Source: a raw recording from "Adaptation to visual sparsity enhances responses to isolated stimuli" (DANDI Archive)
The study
The authors image genetically targeted neurons of the motion-vision pathways in the optic lobe of living, head-fixed Drosophila by two-photon microscopy while the fly views light and dark patterns. They ask whether and how responses depend on stimulus sparsity, that is, whether contrast changes are rare and isolated or dense. The optic lobe is built of repeating columns; neighbouring columns serve neighbouring points of the visual field.

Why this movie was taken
It is one of many recordings collected across ON- and OFF-pathway cell types to compare their responses. Here Tm1 neurons (OFF-pathway medulla cells) express GCaMP6f (brighter = more calcium) in a female aged 2-7 days (w+; R41G07AD/UAS-GC6f; R74G01DBD/+). One optical plane; first minute of a 15 min recording, 0-59.69 s, 195 frames, about 0.31 s apart, each averaging 4 raw frames (13 frames/s stated; the file also carries a conflicting 3). Top: background-subtracted, lightly smoothed fluorescence. Bottom: change from each pixel's clip median (white brighter, black dimmer), more smoothed. Which stimuli were shown, and when, is not recorded; scale unknown. Speckle is photon noise; paired black and white edges or whole-image jumps may be motion, and faint stripes stray stimulus light. Bleaching is uncorrected. The clip was not chosen for its content and may be uneventful.

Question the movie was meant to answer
Does calcium in the Tm1 neurons change during the recording, and if so where, when, in which direction and over how much of the labelled tissue?

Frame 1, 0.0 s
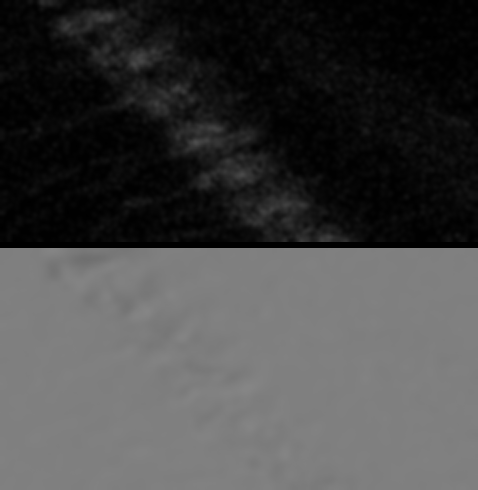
Tm1 neurons carry the OFF signal, the report that a point in the visual field has darkened. From other work, each medulla column holds one Tm1, which is driven mainly by lamina cell L2, depolarises when its point darkens, and releases acetylcholine onto T5 dendrites in the first lobula layer, where OFF-motion direction is computed. Depolarisation opens voltage-gated calcium channels, so GCaMP6f brightens where a Tm1 is active, smoothed by the indicator's kinetics and the 0.31 s sampling. Because neighbouring columns view neighbouring points, an isolated dark spot should recruit one or a few arbors, and a dense or wide-field change should recruit many. The experiment asks how this sparsity shapes the response.

Here the Tm1 arbors form an oblique band of about seven repeated clumps, probably one or a few columns each within one neuropil layer. Thin neurites run from one flank, probably axons or linking fibres; whether the layer is medulla or lobula cannot be settled from this view.

The cells are now near their resting calcium: the clumps are dim and fairly even, and the change map is almost flat. Its weak, paired light-dark texture along the band fits a slight tissue shift better than activity, and no column stands out as active.

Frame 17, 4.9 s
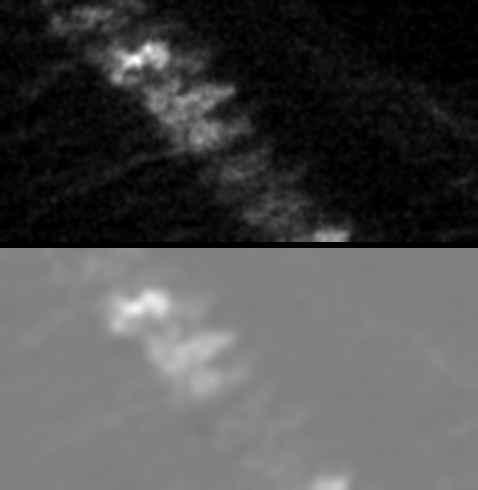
Tm1 neurons in a few neighbouring columns have now loaded strongly with calcium while others along the same layer stay much nearer rest. Probably their patch of the visual field darkened: darkening cuts the photoreceptors' histamine release, L2 depolarises and excites Tm1, and calcium channels open. With stimulus timing unknown, this remains an inference.

Activity began as weak, patchy loading in most columns. At 0.9 s one mid-band clump led, its signal more than doubling, while several others rose by about half to three-quarters; the signals then fluctuated without a clear return to rest until after 3 s. The clump at the cut-off end climbed to nearly three times its resting signal by 2.8 s. By 4.3 s every column was near rest. Three adjacent clumps then rose strongly within about 0.6 s, the end clump brightened again, and the arbors between them changed little. Neurites beside the active group also stand out more, suggesting calcium in the connecting fibres too.

The tissue moved during these seconds, so the weak early rises are less secure, but the large, one-signed, clump-specific increase now argues against movement, and its patchiness suggests column-by-column drive rather than whole-field darkening.

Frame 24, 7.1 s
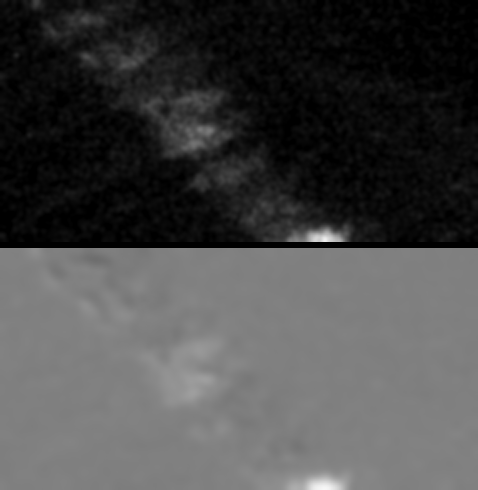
The Tm1 columns that loaded together are now unloading on separate schedules, so they act as independent channels rather than one block. The most strongly active clump at 4.9 s fell to about a quarter of its peak by 5.8 s and is near rest now. Its neighbour held its load until about 5.5 s and had lost more than half of it a second later; the next one along, also loaded at 4.9 s, had faded before brightening again modestly around 6.8 s. The cut-off end clump peaked near 5.2 s, dropped to rest by 6.2 s and is now strongly loaded again, while arbors between stayed low.

Falling drive from L2 probably lets the calcium channels close, and pumps and exchangers then clear calcium, with GCaMP6f unbinding stretching the decay. The staggered peaks could reflect a dark feature crossing neighbouring points, but the separate returns of two clumps fit local flicker equally well.

The linking neurites also dimmed, consistent with calcium there, although a slight tissue shift, seen as paired edges at the far end of the band, could contribute.

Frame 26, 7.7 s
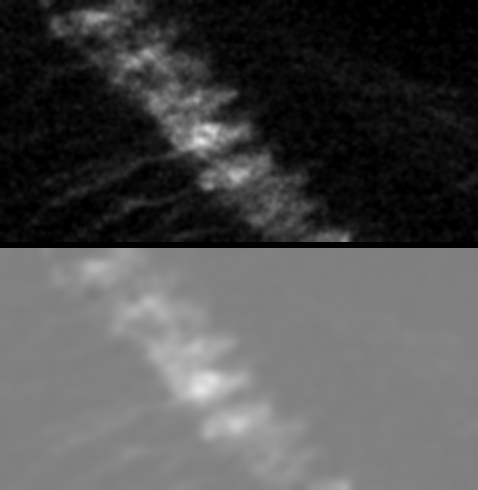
Tm1 neurons along nearly the whole labelled band have now loaded with calcium almost together, the first strong, broad recruitment in this clip. It began locally: by 7.4 s the clump at the far end had brightened while most others stayed low. Within the next 0.3 s the mid-band clumps and those toward the cut-off end rose too, unequally, with two adjacent mid-band clumps strongest. The cut-off end clump kept falling, so the columns still do not act as one block.

Probably a wide dark region, or many dark points at once, reached neighbouring L2 cells and drove their Tm1 partners in parallel. One sampling step is too coarse to tell near-simultaneous darkening from a fast-moving edge.

Neurites on one flank also stand out, consistent with depolarisation opening calcium channels along connecting fibres. The band has shifted slightly sideways, and a focus change could reveal those fibres and exaggerate the rise, but the large, mostly one-signed increase still favours activity.

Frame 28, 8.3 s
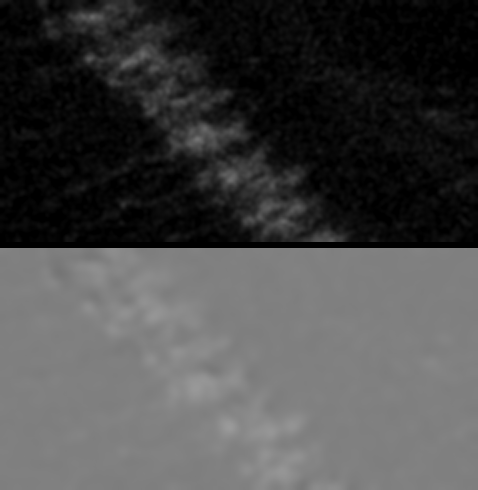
The Tm1 neurons are ending their broad response about as quickly as it began, and not in unison. By 8.0 s the far-end and mid-band columns had lost much of their calcium signal, while the arbors just short of the cut-off end were still loading and peaked; by 8.3 s these had fallen too, leaving a weak, uneven residue.

With the far end rising first at 7.4 s, the mid-band strongest at 7.7 s and this last group at 8.0 s, the order now favours a dark edge or feature sweeping across neighbouring points over strictly simultaneous darkening, though separate local flickers remain possible.

The fast fall suggests L2 drive was brief, or that those points brightened again, so calcium entry stopped and clearance took over. In other studies Tm1 responds transiently to darkening.

The flank neurites faded as well. A focus change may contribute, but it would not easily make neighbouring columns change in opposite directions.

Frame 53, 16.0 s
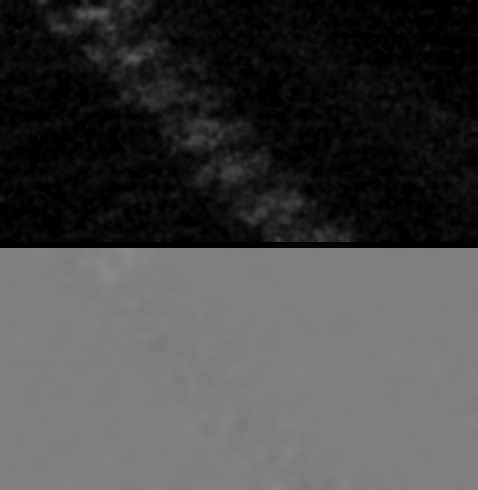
The Tm1 columns have cleared the calcium from the broad response and are now near rest, after local events and a second, weaker broad response. At 9.5 s one clump near the far end had about doubled, with only weak signal in columns farther along; the cut-off end clump then stood out almost alone near 10.8 s and again at 11.7 s. By 12.3 s the band was quiet. Probably single points darkened in turn, each engaging its own L2-to-Tm1 pathway.

The second broad response ran in the opposite order to the first. The column just short of the cut-off end began loading at 12.9 s; by 13.2 s it and its neighbour toward mid-band were clearly loaded, the neighbour to nearly three times rest, while the far end was still at rest. At 13.5 s the far end had loaded weakly and those two columns were already falling. A dark edge travelling back across the same points fits this order, though separate local darkenings could too. The flank neurites nearest the cut-off end brightened first and those nearer the far end followed, which favours calcium in the cells' own fibres over a focus change.

Most columns had cleared by 14.8 s, and a faint far-end excess outlasted them. The return to a similar baseline suggests that clearance keeps pace with these transient inputs.

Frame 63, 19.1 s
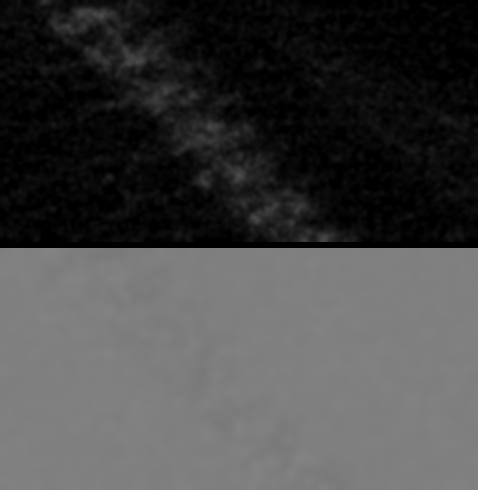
The Tm1 neurons stay at rest across the whole labelled band for about three seconds, the longest quiet stretch noted so far. The weak far-end excess was gone by 16.6 s, and after that no column loaded with calcium. The clumps keep an even, dim baseline, and the change map holds only faint mottling along the band, no larger than its frame-to-frame variation and consistent with slight tissue movement.

Probably no effective darkening reached these points: the screen may have been steady, or changes may have fallen elsewhere in the visual field. Silence need not mean a bright or blank screen, because in other studies Tm1 responds mainly to the onset of darkening, so a maintained dark pattern could also leave little calcium signal.

The simultaneous calm suggests that these columns have little spontaneous calcium activity of their own, which supports reading the earlier local and broad rises as visually driven, though stimulus timing is still unknown.

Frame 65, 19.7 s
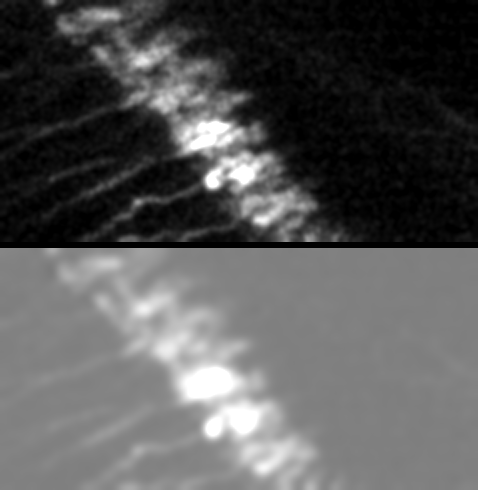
Calcium is now sweeping through the Tm1 columns from the far end toward the cut-off end, ending the quiet stretch with a second strong recruitment of nearly the whole band. At 19.4 s the far-end columns had loaded, the response weakened toward mid-band, and the columns beyond were still at rest. By 19.7 s those had loaded too, two adjacent mid-band clumps most strongly, while the outermost far-end clump was already dimming.

This repeats the order seen from 7.4 to 8.0 s and strengthens the reading of a dark edge crossing neighbouring points, each exciting its Tm1 through L2 in turn. Column-to-column differences in delay remain possible.

The flank neurites follow a similar order: those beside the far-end columns appear first, and those nearer the cut-off end stand out only once their neighbouring clumps load. That favours calcium entering each cell's own fibre, probably its axon, over a focus change, although the slight band shift means focus may still contribute.

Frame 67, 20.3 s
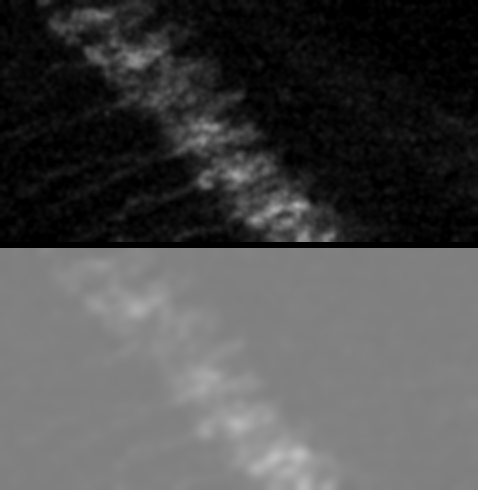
The calcium wave has finished crossing the Tm1 columns, which are now unloading in roughly the order they loaded. At 20.0 s the columns at the cut-off end were still filling and became the strongest in the band, while the two mid-band clumps that led at 19.7 s had already weakened and the far-end columns were close to their residual level. By 20.3 s the cut-off end had fallen too, keeping only a modest excess.

The front took about 0.6 s to cross the visible columns, as it did from 7.4 to 8.0 s. A dark edge moving over neighbouring points remains the likeliest cause, and opposite changes in adjacent columns rule against focus alone. Each column's quick fall suggests brief L2 drive, after which calcium clearance dominates.

The flank neurites dimmed as well, but the one nearest the cut-off end did not brighten at 20.0 s with its neighbouring clumps, so my earlier pairing of each fibre with the adjacent clump was too strict.

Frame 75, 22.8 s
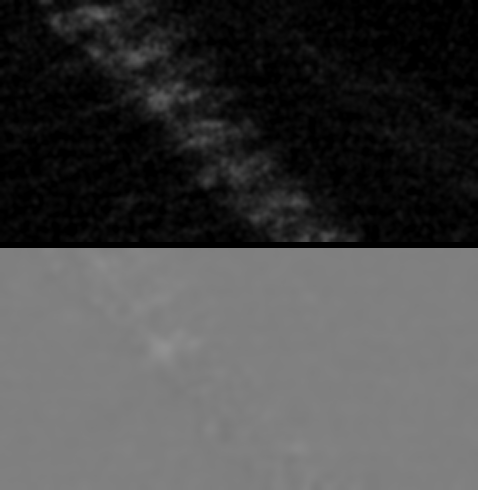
The Tm1 neurons have cleared most of the wave's calcium, but a few columns toward the far end were recruited again before the band settled. At 20.6 s the clump just inside that end loaded strongly while columns toward the cut-off end were still unloading. It then faded, and the outermost clump became the strongest by 21.5 s. From 21.8 s a weak excess stood out in the next clump toward mid-band, and it still lingers although its neighbours are near rest.

This order skips back and forth along the band, unlike the preceding wave, so separate local darkenings, each acting through its own L2 input, probably explain it better than another edge crossing. Fresh calcium entry in one column during clearance in others also argues against focus change as the main cause.

The lingering signal could reflect weak repeated drive or slower clearance, and is small enough that slight movement may contribute. The flank neurites have faded with the band, consistent with their calcium falling too.

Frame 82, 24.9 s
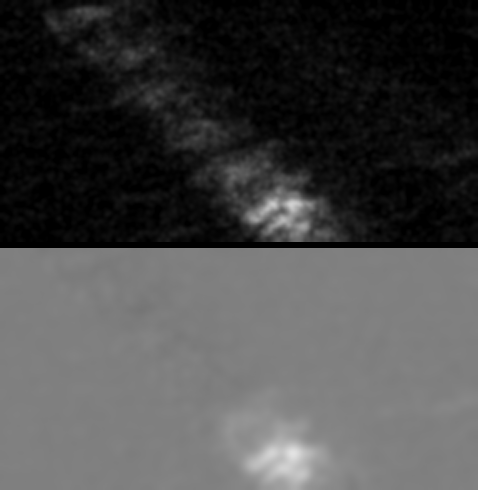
Tm1 neurons at the cut-off end of the band have abruptly loaded with calcium while the rest stays at rest, giving one of the most sharply confined strong responses so far. The lingering excess toward the far end persisted through 23.7 s and was gone by 24.0 s, leaving every column quiet until 24.6 s. Within the next 0.3 s the clump just short of the cut-off end rose to more than four times its resting signal, the end clump nearly tripled, and the neighbour toward mid-band rose less.

Probably a dark feature reached these points and L2 excited their Tm1 cells. The weaker neighbour may be only partly covered, or only starting to respond. The strong sweep at 19.4-20.0 s reached this end last, so an edge arriving here first would be travelling the opposite way, as the weaker response at 13.2 s suggested; an isolated local darkening fits equally well so far.

A faint fibre on the flank opposite the other neurites also stands out, but it lies away from the loaded arbors, so a slight tissue shift may explain it. The shift could not produce such a large, one-signed, local rise.

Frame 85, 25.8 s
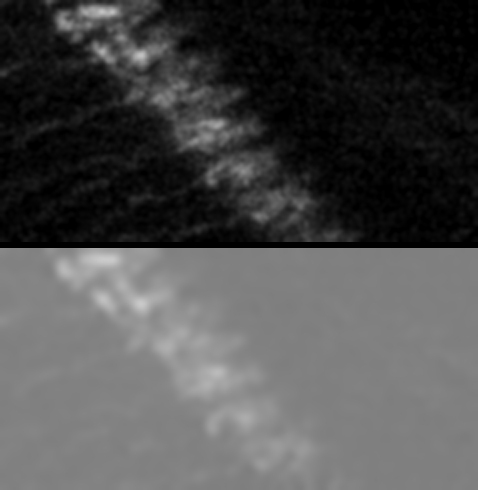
Calcium has now swept through the Tm1 columns from the cut-off end to the far end, so the local rise at 24.9 s was the leading edge of a broad response, not an isolated event. By 25.2 s the columns from just short of the cut-off end to mid-band were strongly loaded while the outermost far-end clump was still at rest. By 25.5 s the far end had caught up and was among the strongest, and the cut-off end was falling. All are now unloading, with the last recruited still highest.

A dark edge moving the opposite way to the one at 19.4-20.0 s is the likeliest cause, and this strong reversed response confirms the order seen weakly at 13.2 s. The reversal argues against fixed column-to-column delays as the source of the order. The crossing again took about 0.6 s. Strong responses to both directions fit Tm1 reporting local darkening, with direction computed downstream in T5.

The flank neurites followed the same reversed order and then dimmed, supporting calcium in the cells' own fibres.

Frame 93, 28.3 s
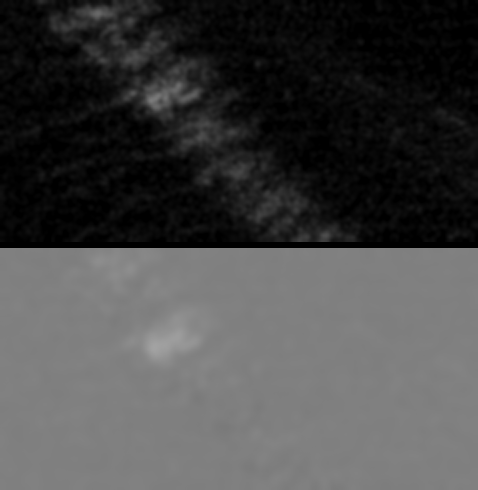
Tm1 neurons from mid-band to the far end reloaded with calcium before the reversed wave had cleared, while columns toward the cut-off end kept unloading. By 26.2 s two adjacent mid-band clumps were already gaining, and the far-end clumps followed by 26.5 s. The mid-band clump nearer the far end became the strongest, at about five times its rise above rest; its neighbour toward the cut-off end declined from 26.8 s and the far-end clumps from about 27.1 s, while it stayed strong until 27.4 s and now holds the only clear excess.

The response narrowed in place instead of travelling, so renewed darkening confined to these points, acting through their own L2 cells, is more likely than another edge crossing. The longer signal in one column could mean repeated or prolonged drive, or slower clearance from a higher load; the clip cannot separate these.

The neurite meeting the mid-band clump nearer the cut-off end stood out through 27.1 s, and the one meeting its longer-lasting neighbour still did at 27.4 s. That fits calcium in each cell's own fibre, although slight movement may contribute.

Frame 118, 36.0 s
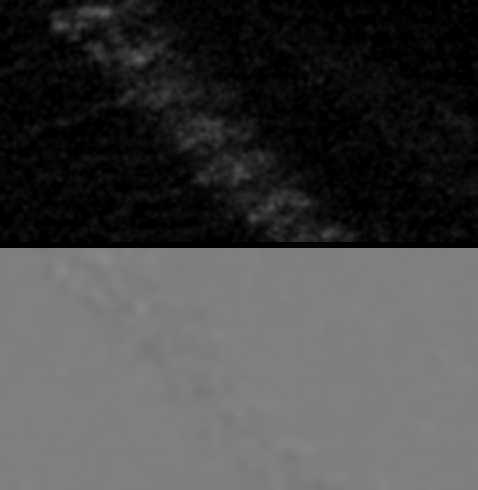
The Tm1 neurons cleared the last confined response, were recruited broadly once more, and are now back at rest. The column still loaded at 28.3 s was almost at baseline by 29.5 s, and the whole band was quiet at 30.8 s. Faint loading began at the far end at 31.7 s. By 32.0 s most columns had risen by half to double, and at 32.3-32.6 s the two clumps at the cut-off end became by far the strongest, up to four times their resting signal, and held it until about 32.9 s while the others cleared. Only a faint excess remained by 33.5 s, mainly between mid-band and the far end, and none by 34.8 s.

The peaks come later toward the cut-off end, so a dark edge travelling from the far end, acting through successive L2 cells, is likely. It drove most columns much less than the sweep at 19.4 s did, perhaps because it darkened their points less. The fibre nearest the cut-off end outlasted the others with its own clump, which favours calcium in that fibre over a focus change.

Broad responses so far began near 7.4, 13.2, 19.4, 24.9 and 31.7 s, about 6 s apart and alternating in direction, which points to a repeating stimulus schedule more than spontaneous activity.

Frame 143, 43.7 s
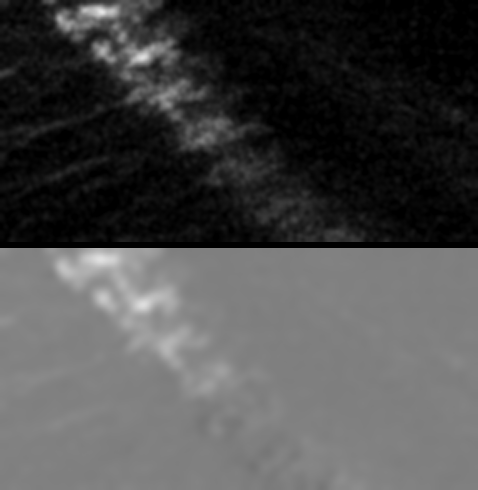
Calcium has now loaded steeply into the Tm1 columns at the far end, after one brief local response and then the longest rest of the clip so far. At 37.5 s the column between mid-band and the cut-off end rose to nearly three times its resting signal, and its two neighbours rose by about half. It had lost half of this by 37.8 s and was at rest by 38.5 s. The band shifted at the same moment, but shift alone would not raise one column so strongly, so a local darkening acting through its L2 is likely. The same column led the reversed response at 13.2 s, about 24.3 s earlier. From 38.5 to 43.4 s every column stayed at rest.

The load now falls off in steps from the far end to mid-band, and the columns toward the cut-off end remain near baseline. This gradient closely resembles 19.4 s, again about 24.3 s earlier, so a dark edge has probably reached the far-end points first. A single moment cannot show travel, and darkening confined to that half would look similar.

Flank neurites stand out mainly alongside the loaded half, consistent with calcium in those cells' own fibres.

The response near 37.5 s keeps to the roughly 6 s spacing of the broad responses before it, which strengthens the idea of a repeating stimulus.

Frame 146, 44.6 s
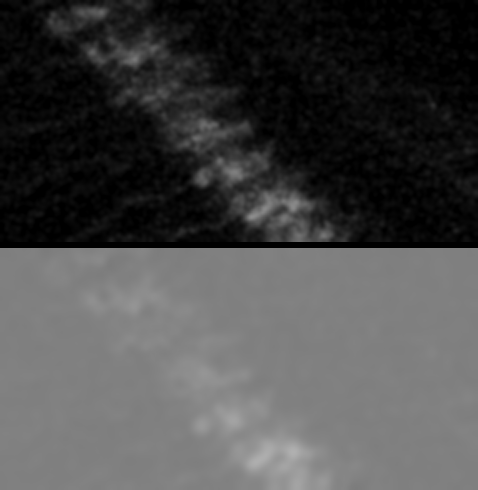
The far-end load at 43.7 s was the leading edge of another calcium sweep through the Tm1 columns, not darkening confined to that half. By 44.0 s the columns from mid-band to just short of the cut-off end had filled and become the strongest, while the outermost far-end clump was already falling. At 44.3 s the cut-off end led, and now every column is unloading, with the last recruited still highest.

This order has now recurred at 7.4, 19.4, 31.7 and 43.7 s, about 12 s apart, and this crossing again took about 0.6 s. A dark edge exciting successive L2-to-Tm1 pathways remains likeliest, and the short signal in each column fits transient drive followed by clearance. This sweep matches the one at 19.4 s in strength as well as order, whereas those at 7.4 and 31.7 s were weaker, so strong and weak passes probably alternate within a cycle of about 24.3 s.

The fibres beside the far end faded first, while those nearest the cut-off end outlasted them, supporting calcium in each cell's own fibre, although the band shifted slightly.

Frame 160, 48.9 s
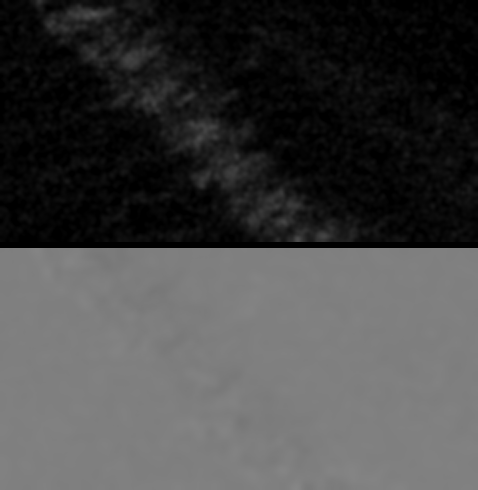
The Tm1 columns cleared the sweep's calcium, but two smaller, local recruitments followed before the band went quiet. By 45.2 s the clumps just inside the far end had reloaded and become the strongest, while the cut-off end kept unloading. One mid-band clump then gained, peaked near 45.8 s at about twice its resting signal, far below the sweep, and stood almost alone by 46.2 s as the others faded. It was nearly at baseline by 46.8 s, and the band has stayed at rest since, with only movement-like mottling.

Separate darkenings, each acting through its own L2 input, are likely. A feature moving from the far end and stopping at mid-band is less likely but not excluded. A similar reload just inside the far end followed the 19.4 s sweep, and reloading also followed the reversed one, so the stimulus may pair a wide edge with later local changes; intrinsic rebound is a weaker alternative.

A faint flank neurite leading toward the mid-band clump stood out with it at 45.8-46.2 s, consistent with calcium in that cell's own fibre. The mid-band column's fall within about 0.6 s again suggests brief drive and prompt clearance.

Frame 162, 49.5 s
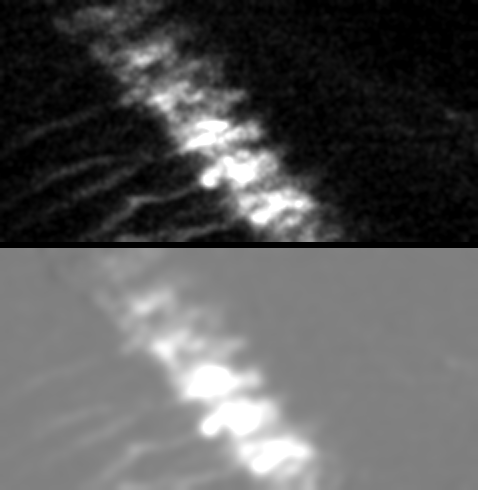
Calcium is again sweeping through the Tm1 columns from the cut-off end toward the far end, the second strong wave in this reversed direction. At 49.2 s the column just short of the cut-off end had loaded steeply, those on either side of it less, and those beyond stayed near rest. By 49.5 s mid-band columns had become strongest, the front had reached the inner far-end clumps, and the outermost far-end clump had barely risen. A dark edge exciting successive L2-to-Tm1 pathways remains likeliest.

This wave began about 5.5 s after the last forward sweep, as the one at 24.9 s did, and both strong directions have recurred after about 24.3 s. The same interval links the weaker sweeps starting at 7.4 and 31.7 s and the responses at 13.2 and 37.5 s. Responses therefore alternate in direction about every 6 s within a 24 s cycle, which strongly favours a repeating stimulus over spontaneous activity.

Flank fibres strengthened with the band, one ending in a brightly loaded knob on a mid-band arbor, as at 19.7 s, probably where the cell's own fibre joins it; slight movement may contribute.

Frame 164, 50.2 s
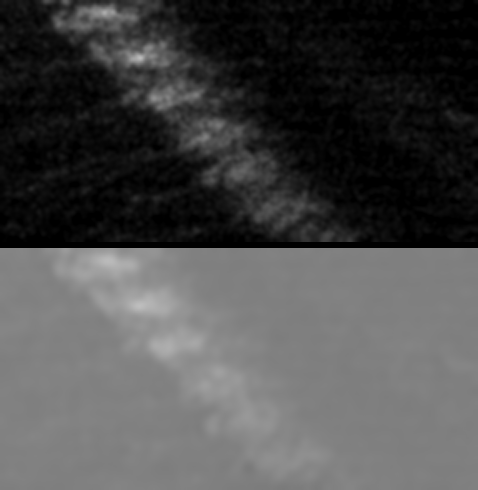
The reversed calcium wave has reached the far end, and every Tm1 column is now unloading. By 49.8 s the outermost far-end clump had jumped from barely raised to among the strongest, while the mid-band columns and those near the cut-off end were already losing calcium. The signal now grades from a modest excess at the far end to almost baseline at the cut-off end, so each column's residue reflects how recently it was recruited, as expected if brief L2 drive is followed by similar clearance everywhere.

The crossing again took about 0.6 s and closely reproduces the reversed wave at 24.9-25.8 s, supporting a repeated dark edge rather than spontaneous activity.

The fibre meeting an inner far-end clump strengthened at 49.8 s while those nearer the cut-off end weakened, and the knob dimmed with its own mid-band arbor. Focus change would not easily produce these opposite changes, so they favour calcium in each cell's own fibre. All the fibres have since faded.

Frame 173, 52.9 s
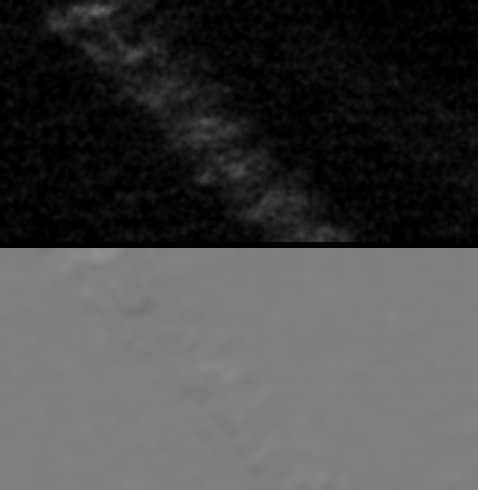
The Tm1 columns have cleared the reversed wave's calcium and, after a weak patchy reload, are back near rest. Clearance followed recruitment order: by 50.5 s the columns toward the cut-off end were close to baseline while the inner far-end clumps stayed loaded, and by 51.1 s only a modest excess remained there. At 51.4 s one mid-band clump and the outermost far-end clump had regained calcium, and at 51.7 s one near the cut-off end had too; none even doubled its resting signal, and the arbor between the mid-band and cut-off clumps barely changed. The mid-band clump was at rest again by 52.3 s. The far end cleared last and keeps only a slight excess, small enough for movement to contribute.

Separate local darkenings acting through individual L2 inputs probably caused the reload. After the earlier reversed wave the reload also spanned mid-band to the far end, but it was several times stronger and lasted longer, so the wide sweeps repeat more faithfully than what follows them. Different local stimuli or adaptation could each explain that; a fixed intrinsic rebound fits less well.

